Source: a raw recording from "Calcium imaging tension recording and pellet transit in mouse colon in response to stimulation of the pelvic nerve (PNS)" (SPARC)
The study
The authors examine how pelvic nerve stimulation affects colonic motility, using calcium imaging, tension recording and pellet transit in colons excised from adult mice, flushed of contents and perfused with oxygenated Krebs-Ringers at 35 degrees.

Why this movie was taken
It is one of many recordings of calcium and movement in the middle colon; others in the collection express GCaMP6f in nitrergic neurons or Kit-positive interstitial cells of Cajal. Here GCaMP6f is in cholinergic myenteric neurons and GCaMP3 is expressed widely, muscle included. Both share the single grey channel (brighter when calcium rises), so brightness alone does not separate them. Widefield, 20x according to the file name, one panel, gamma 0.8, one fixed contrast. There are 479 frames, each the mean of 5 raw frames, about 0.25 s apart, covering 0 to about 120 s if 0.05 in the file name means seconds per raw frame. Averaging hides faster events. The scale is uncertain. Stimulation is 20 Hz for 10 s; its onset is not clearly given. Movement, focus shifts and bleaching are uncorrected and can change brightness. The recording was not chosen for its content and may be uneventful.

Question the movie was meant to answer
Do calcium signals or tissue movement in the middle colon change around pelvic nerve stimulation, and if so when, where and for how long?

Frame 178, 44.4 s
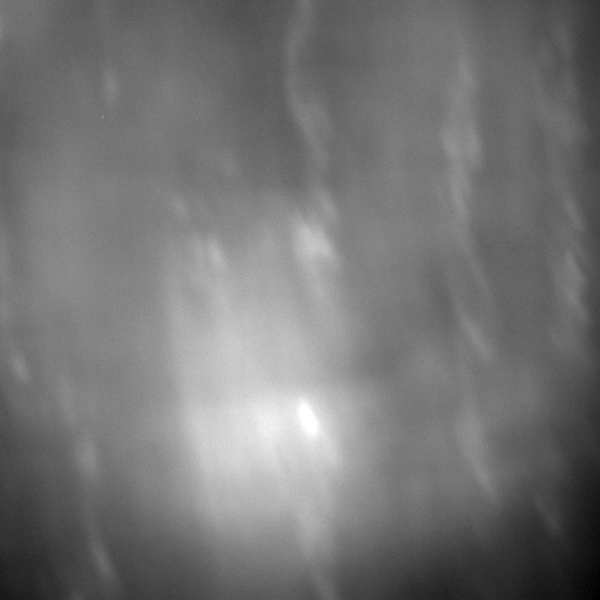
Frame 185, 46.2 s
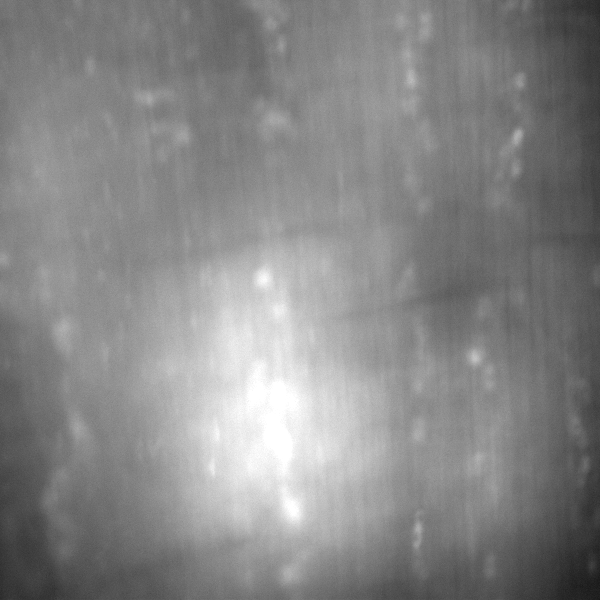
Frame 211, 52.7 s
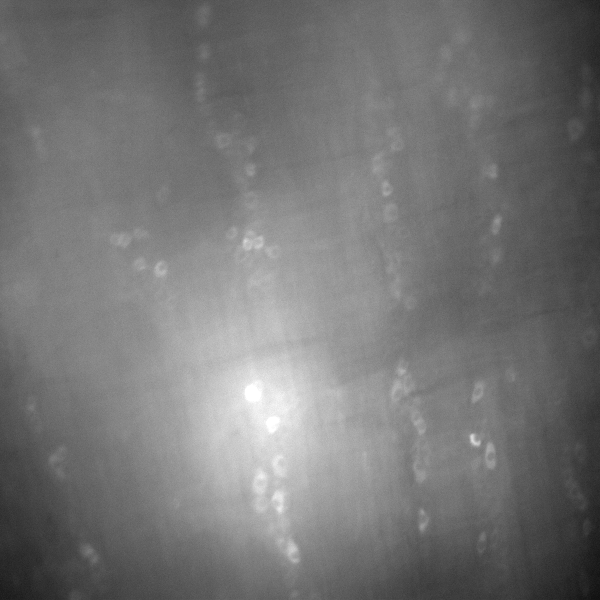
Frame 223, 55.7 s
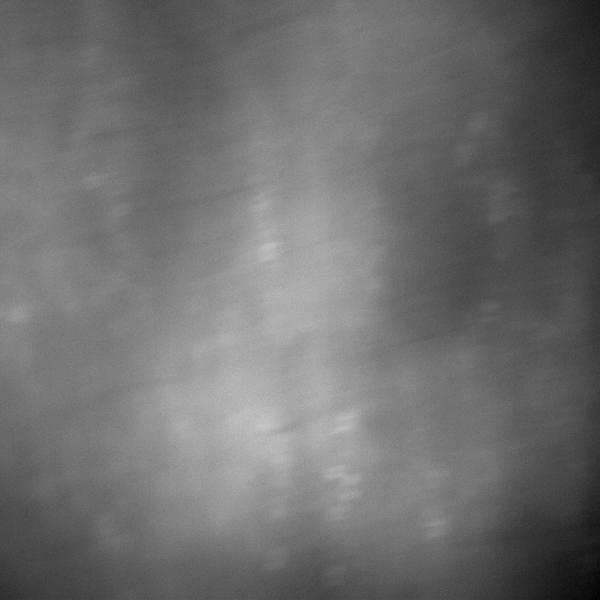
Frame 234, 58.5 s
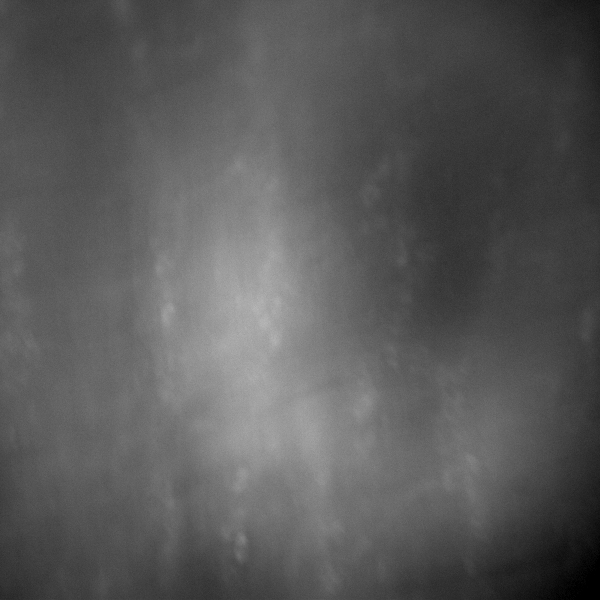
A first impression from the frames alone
Near-synchronous field-wide calcium pulses at 1-1.6 per second, slowing as the contraction ends. Notes: diffuse fluorescence steps nearly in phase across the field, about 1.6 per second at 44-50 s and about 1 per second by 52-57 s. Pulses of about 1.2 per second return in the second contraction. They are much faster than the 6 s resting rhythm. Other work: cholinergic neurons in similar tissue oscillate at about 1.9 Hz during contractions. Inference: a shared neural oscillator may impose fast pulses on muscle and slow as drive wanes. The pulses continue after a 30-40 s train would have ended, so the circuit would be sustaining them itself. Sampling near 4 Hz and averaging leave aliasing possible.

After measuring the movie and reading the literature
Colon muscle calcium pulses slow as contraction fades
In four of four recordings with the muscle calcium marker, the mouse colon wall flashes almost in unison once or twice a second during a contraction recorded with pelvic nerve stimulation, and in at least three of the four the flashes clearly slow as it fades.

Neural pacing and causation by the nerve train cannot be tested here: there is no blocker, no second colour, no unstimulated contraction and no raw-rate data. What can be tested is whether the pulses and their slowing are real, and whether muscle carries them.

In the main movie the whole field pulses at an apparent 1.64 Hz at 44-50 s, near 1 Hz at 51-58 s and 0.66 Hz at 58-65 s, with 1.24 Hz in a second contraction. Median intervals grow from 0.57 to 1.42 s. This does not depend on the peak threshold; the spectral centroid falls from 1.52 to 0.73 Hz while pulse size holds.

The pulses appear in 4 of 4 movies with the muscle indicator and 0 of 2 without it (one nNOS, one Kit). Slowing is clear in 3 of 4; in the 0607 movie it weakens to rho 0.24 when no threshold is used, although the centroid falls too.

Movement was the main rival. The nNOS and Kit tissues travel as far and change sharpness comparably, yet their fast modulation is 0.18% and 0.93% against 3.9-7.8%. Intensity change is not consistently tied to displacement. Against a pure calcium reading, brightness and sharpness correlate weakly and negatively (down to -0.34), and some difference images show blotches of opposite sign, so a small blur or folding component exists.

Muscle is the likely source. Tissue between cell bodies carries the pulses (r 0.88), the mean cell-body excess does not (r -0.01), but 15 of 99 candidate cells correlate above 0.5 over only 16 frames. The same laboratory states that muscle signal contaminated neurons in CAGGS-GCaMP3 tissue. The reader's shared neural oscillator is plausible from print, not shown here.

Averaging five frames and sampling at 4 Hz cannot create the slowing from a constant rate, but can disguise an early 2.35 Hz as 1.64 Hz. The starting rate is thus open. If the published protocol applies, stimulation ended near 40 s and the pulses outlast it by about 24 s, as expected when PNS evokes a contraction resembling a spontaneous one.

The nearest opened paper, PMC8355373, already describes synchronous muscle potentials near 2 Hz over at least 30 mm with frequency decreasing over time. PMC11937701 mentions individual circular-muscle calcium peaks in spontaneous contractions, and PMC7418536 aligns 1.8 Hz muscle oscillations with nerve bursts. What is left is the slowing seen as calcium in pelvic nerve recordings: a new case of a known kind. A handover between cholinergic and slower drives is conjecture.

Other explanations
1. Movement or focus changes making the pulses: about 7%. For: opposite-signed blotches in difference images; sharpness r -0.19, -0.34, -0.03, -0.34 in the 4 movies; some nonzero displacement correlations (up to 0.55 for level). Against: those correlations are inconsistent in sign; nNOS and Kit tissue moves and refocuses comparably with much smaller fast modulation. In Kit and nNOS, intensity does follow sharpness (r 0.88 and 0.63), so this check can detect focus-driven brightness.
2. Lamp or camera flicker: under 1%; absent at rest and in 2 of 2 other-indicator movies.
3. Sampling and averaging: cannot create the pulses from nothing or turn a constant rate into a slowing one, but can fold an early rate of 2.0-2.4 Hz down to 1.6-1.98 Hz and halve its amplitude. The starting rate is therefore not known.
4. Myogenic bursts without patterned neural input: about 10-15%, most plausible for the late 0.6-0.9 Hz phase; TTX leaves activity near 1 Hz in print.
5. Neuronal GCaMP6f light dominating: about 5%; mean cell-body excess does not pulse, but individual cells may.

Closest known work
Nearest: PMC8355373 (opened in part): mouse colon, extracellular muscle recordings; junction potentials synchronous near 2 Hz over at least 30 mm, with the text stating that cross-correlation periodicity increases with time, consistent with decreasing frequency. 1.7 +/- 0.4 Hz in rod-distension complexes. Same: synchrony, rate, slowing. Differs: electrical, distension-evoked, longer distances.
PMC11937701 (opened in part): same preparation and stimulus; muscle calcium peaks, 1.9 Hz cholinergic oscillations. Differs: no slowing found, no muscle calcium for PNS.
PMC7418536 (opened in part): 1.8 Hz muscle oscillations aligned with 1.9 Hz nerve bursts. Differs: electrical, spontaneous, mean rates.
PMC4639702 (opened in part): GCaMP3 in neurons and glia; passages read do not treat muscle pulse rate.
Left as new: the slowing seen as calcium, in PNS recordings, down to 0.6-0.9 Hz. Spencer et al. 2018 and Bywater et al. 1989, cited by these papers, were not opened and may report it.

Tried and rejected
First displacement script failed on a library argument, redone. Propagation delay: values 21 ms or less with inconsistent signs at 250 ms sampling; unresolved. Possibility that a fixed peak threshold created the slowing: tested at four thresholds, with a threshold-free centroid and surrogates; rejected in 3 movies, not fully in 0607. Focus as driver: tested, weak negative correlations only. Soma test is short and uses automated candidates. Spearman p values treat intervals as independent and are indicative only. Searches for slowing within a contraction gave nothing closer than PMC8355373.

